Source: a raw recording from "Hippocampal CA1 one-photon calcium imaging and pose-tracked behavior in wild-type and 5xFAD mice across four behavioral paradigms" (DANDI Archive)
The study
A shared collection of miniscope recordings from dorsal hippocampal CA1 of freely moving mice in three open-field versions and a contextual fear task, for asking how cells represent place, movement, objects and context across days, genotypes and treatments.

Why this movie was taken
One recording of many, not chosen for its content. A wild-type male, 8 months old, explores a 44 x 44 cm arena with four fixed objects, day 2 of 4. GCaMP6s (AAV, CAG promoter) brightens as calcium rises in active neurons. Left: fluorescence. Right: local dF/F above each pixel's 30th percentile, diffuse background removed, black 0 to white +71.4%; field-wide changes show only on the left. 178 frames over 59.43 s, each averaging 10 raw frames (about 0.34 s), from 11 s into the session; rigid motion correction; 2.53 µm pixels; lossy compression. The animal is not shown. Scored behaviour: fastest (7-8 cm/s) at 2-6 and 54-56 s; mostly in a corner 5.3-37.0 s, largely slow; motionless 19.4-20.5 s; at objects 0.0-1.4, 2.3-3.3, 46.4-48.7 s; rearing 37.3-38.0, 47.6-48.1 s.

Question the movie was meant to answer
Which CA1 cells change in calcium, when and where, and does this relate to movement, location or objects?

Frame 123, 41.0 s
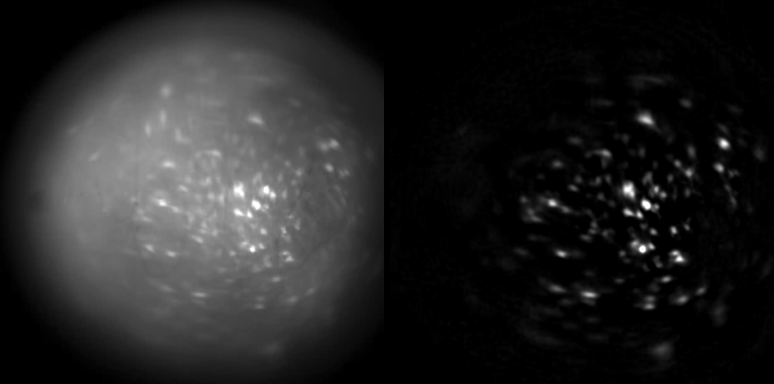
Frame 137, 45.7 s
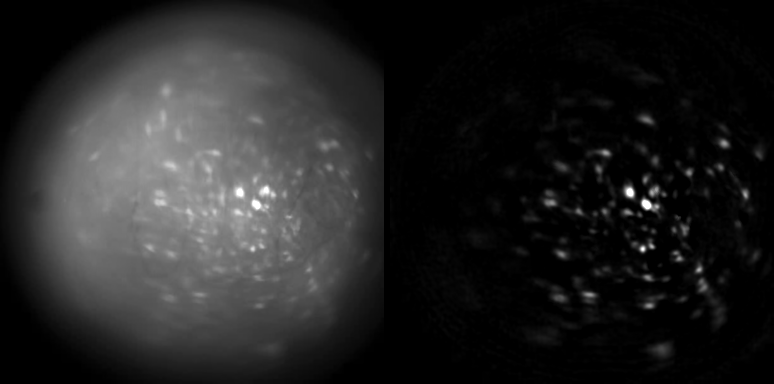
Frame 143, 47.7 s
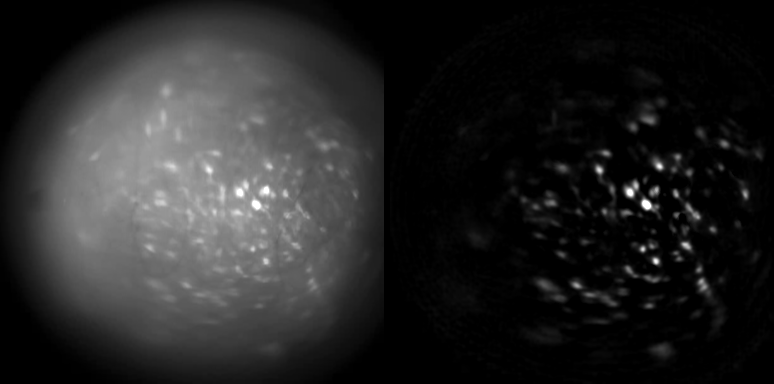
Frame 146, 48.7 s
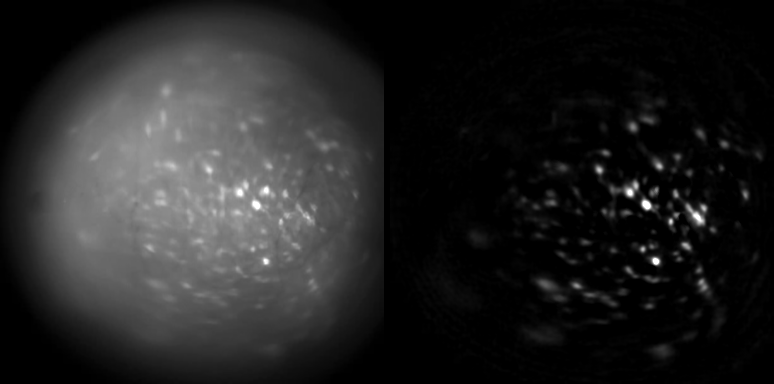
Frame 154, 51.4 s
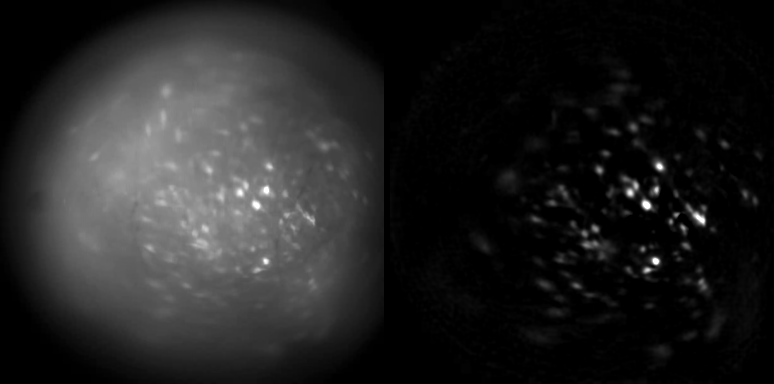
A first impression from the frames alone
A slow signal assembles along one line, apparently from the outer edge as well as from the inner soma. Frames: a soft column at the margin is visible by about 40.6 s. An inner soma lights at 42.6-44 s, and a beaded trail between the two fills in by 45-47 s and lasts to about 51 s. The notes describe the trail growing outward but not the earlier outer column. Inference: this takes several seconds, too slow for back-propagating spikes in one neuron. Candidates are a slow wave along a glial or perivascular process, separate aligned cells, or an early stage of the edge wave seen near there at 49-58 s.

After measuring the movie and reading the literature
A glowing "trail" is probably several separate cells
A line of light that seemed to assemble slowly from both ends at the edge of a mouse hippocampus recording is probably a handful of separate cells that brightened at different times and happened to lie in a row.

Two limits come first. This is one event in one 59 s clip, and testing independence at zero lag cannot by itself exclude a slow delayed wave: shifted by 2.4-4.0 s, traces of soma, middle and column correlate at 0.64-0.85, as any one-event sequence would. Demixing also failed to isolate the outer column.

In one-photon recordings of CA1, light from neurons at different depths falls on the same pixels, and cells near the lens edge are blurred. The question was whether a line of light at the lower right margin is one structure carrying a slow signal.

The line is real. It is present in dF/F recomputed from the left panel, with sub-pixel motion and no repeated frames. The first reader's timing is right: a soft outer column comes up at 40.3-41.0 s, an inner soma at 42.3 s, the middle at about 45 s. The outermost tail follows, half-rising at 50 s.

A slow wave along one process is not supported. The kymograph shows stationary blocks, in the order outer, inner, middle, outermost. Of 10 pairs among five parts, one (bead and bridge) clearly rises together; soma and column are weakly related over the whole clip but not within the event. Factorisation separates the soma, a side cell, the twin bead and a neighbouring cell. Two days later in the same mouse, soma and bead positions peak at 31.6 and about 10 s with zero correlation, while some other pairs there do correlate (column with soma 0.44, bridge with neighbour 0.84).

Slowly assembled lines of this length are not rare: 10 further sites in this movie, and 3 of 5 other movies at a matched threshold. At its best frame, however, this trail was the most continuous line in the centre of the field.

I therefore infer, at about 75%, mostly separate neurons in a chance row. The middle 60 µm may be one neuron with a process. The column's and the bridge's earlier activity cannot be used as proof of independence, because they follow corner glow (0.83) and a neighbour cell (0.96). Projection through depth and ten-frame averaging could have produced the continuous, slow look; cell identity and the cause of the sequence are untested.

Nearest known work is CNMF-E (PMC5871355), on overlapping and out-of-focus cells; margin blur by GRIN lenses is documented. AAV-related calcium microwaves are 200-300 µm wide, unlike this. The record does not mention the trail and no source paper was found.

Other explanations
1. One neuron with a process for the middle 60 µm (twin bead + bridge), about 35% for that stretch, compatible with the main explanation. For: near-synchronous rise (r 0.75), bead r 0.85 on day 4. Against: bridge falls by 49.4 s, bead by 54-55 s; bridge is contaminated by the (325,296) cell.
2. Slow wave in a glial or perivascular process, about 7%. For: seconds-long sequence, linear shape, lagged correlations. Against: order not monotonic, stationary blocks, no common firing of soma and bead on day 4, visible dark vessel arc does not run along the trail.
3. Aberrant AAV calcium microwave, about 3%. Published: 200-300 µm across, 5-25 µm/s; here discrete parts without a front.
4. Edge or corner glow, about 10% as a large contributor to column and tail, not to soma, bead or bridge. For: column's early event follows glow (r 0.83). Against: during 38-54 s r is -0.31.
5. Movie processing or motion making the whole trail, about 5%. Ten-frame averaging (0.34 s) hides anything faster; one-photon projection certainly merges depths and gives the continuous look; baseline subtraction and smoothing help bridge gaps. Motion is sub-pixel.

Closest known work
Nearest: PMC5871355 (opened; CNMF-E): overlapping and out-of-focus neurons in microendoscope data, separated by time course. Same situation; it does not describe an apparent trail. Nothing of substance is left as new, only this one example.
PMC7842953 (opened): structured background from neurons outside the focal plane; same optics.
PMC12048154 (opened): GRIN lens off-axis aberration blurs and merges marginal neurons; two-photon, longer lenses.
PMC11265795 (opened): CA1 calcium microwaves after AAV-synapsin indicators, 200-300 µm, 5-25 µm/s; broad travelling waves, unlike this.
PMC12933062 (opened): no anatomical clustering of CA1 place tuning, bleed-through named as a concern; about tuning, not event order.
PMC8775446 (opened): one-photon CA1 in exploring mice; nothing on trails in passages read.

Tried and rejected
Wave reading: kymographs and onset times gave stationary blocks out of spatial order. Inward shift of peak times (45.7 to 48.0 s over bridge and bead) is real in the traces; half-rises are 45.0-45.7 s, and overlap may explain it, not proven. Amplitude correlations of soma and column (0.8) reflect one shared epoch; derivatives and shift nulls used instead. Two points of my first draft are withdrawn: independent early activity of column and of bridge, because they follow corner glow and a neighbour cell. NMF with 6 components did not separate all parts and the column never separated; first NMF run failed. Onset chains: 15 against 7.3 ± 4.6 shuffled here; in two other movies they exceed shuffle clearly (119 vs 70, 309 vs 116), so alignment of near-in-time cells can exceed chance in some movies, possibly from split cells; not pursued. Fixed-threshold coverage is partly circular and display-dependent; repeated at matched dF/F.

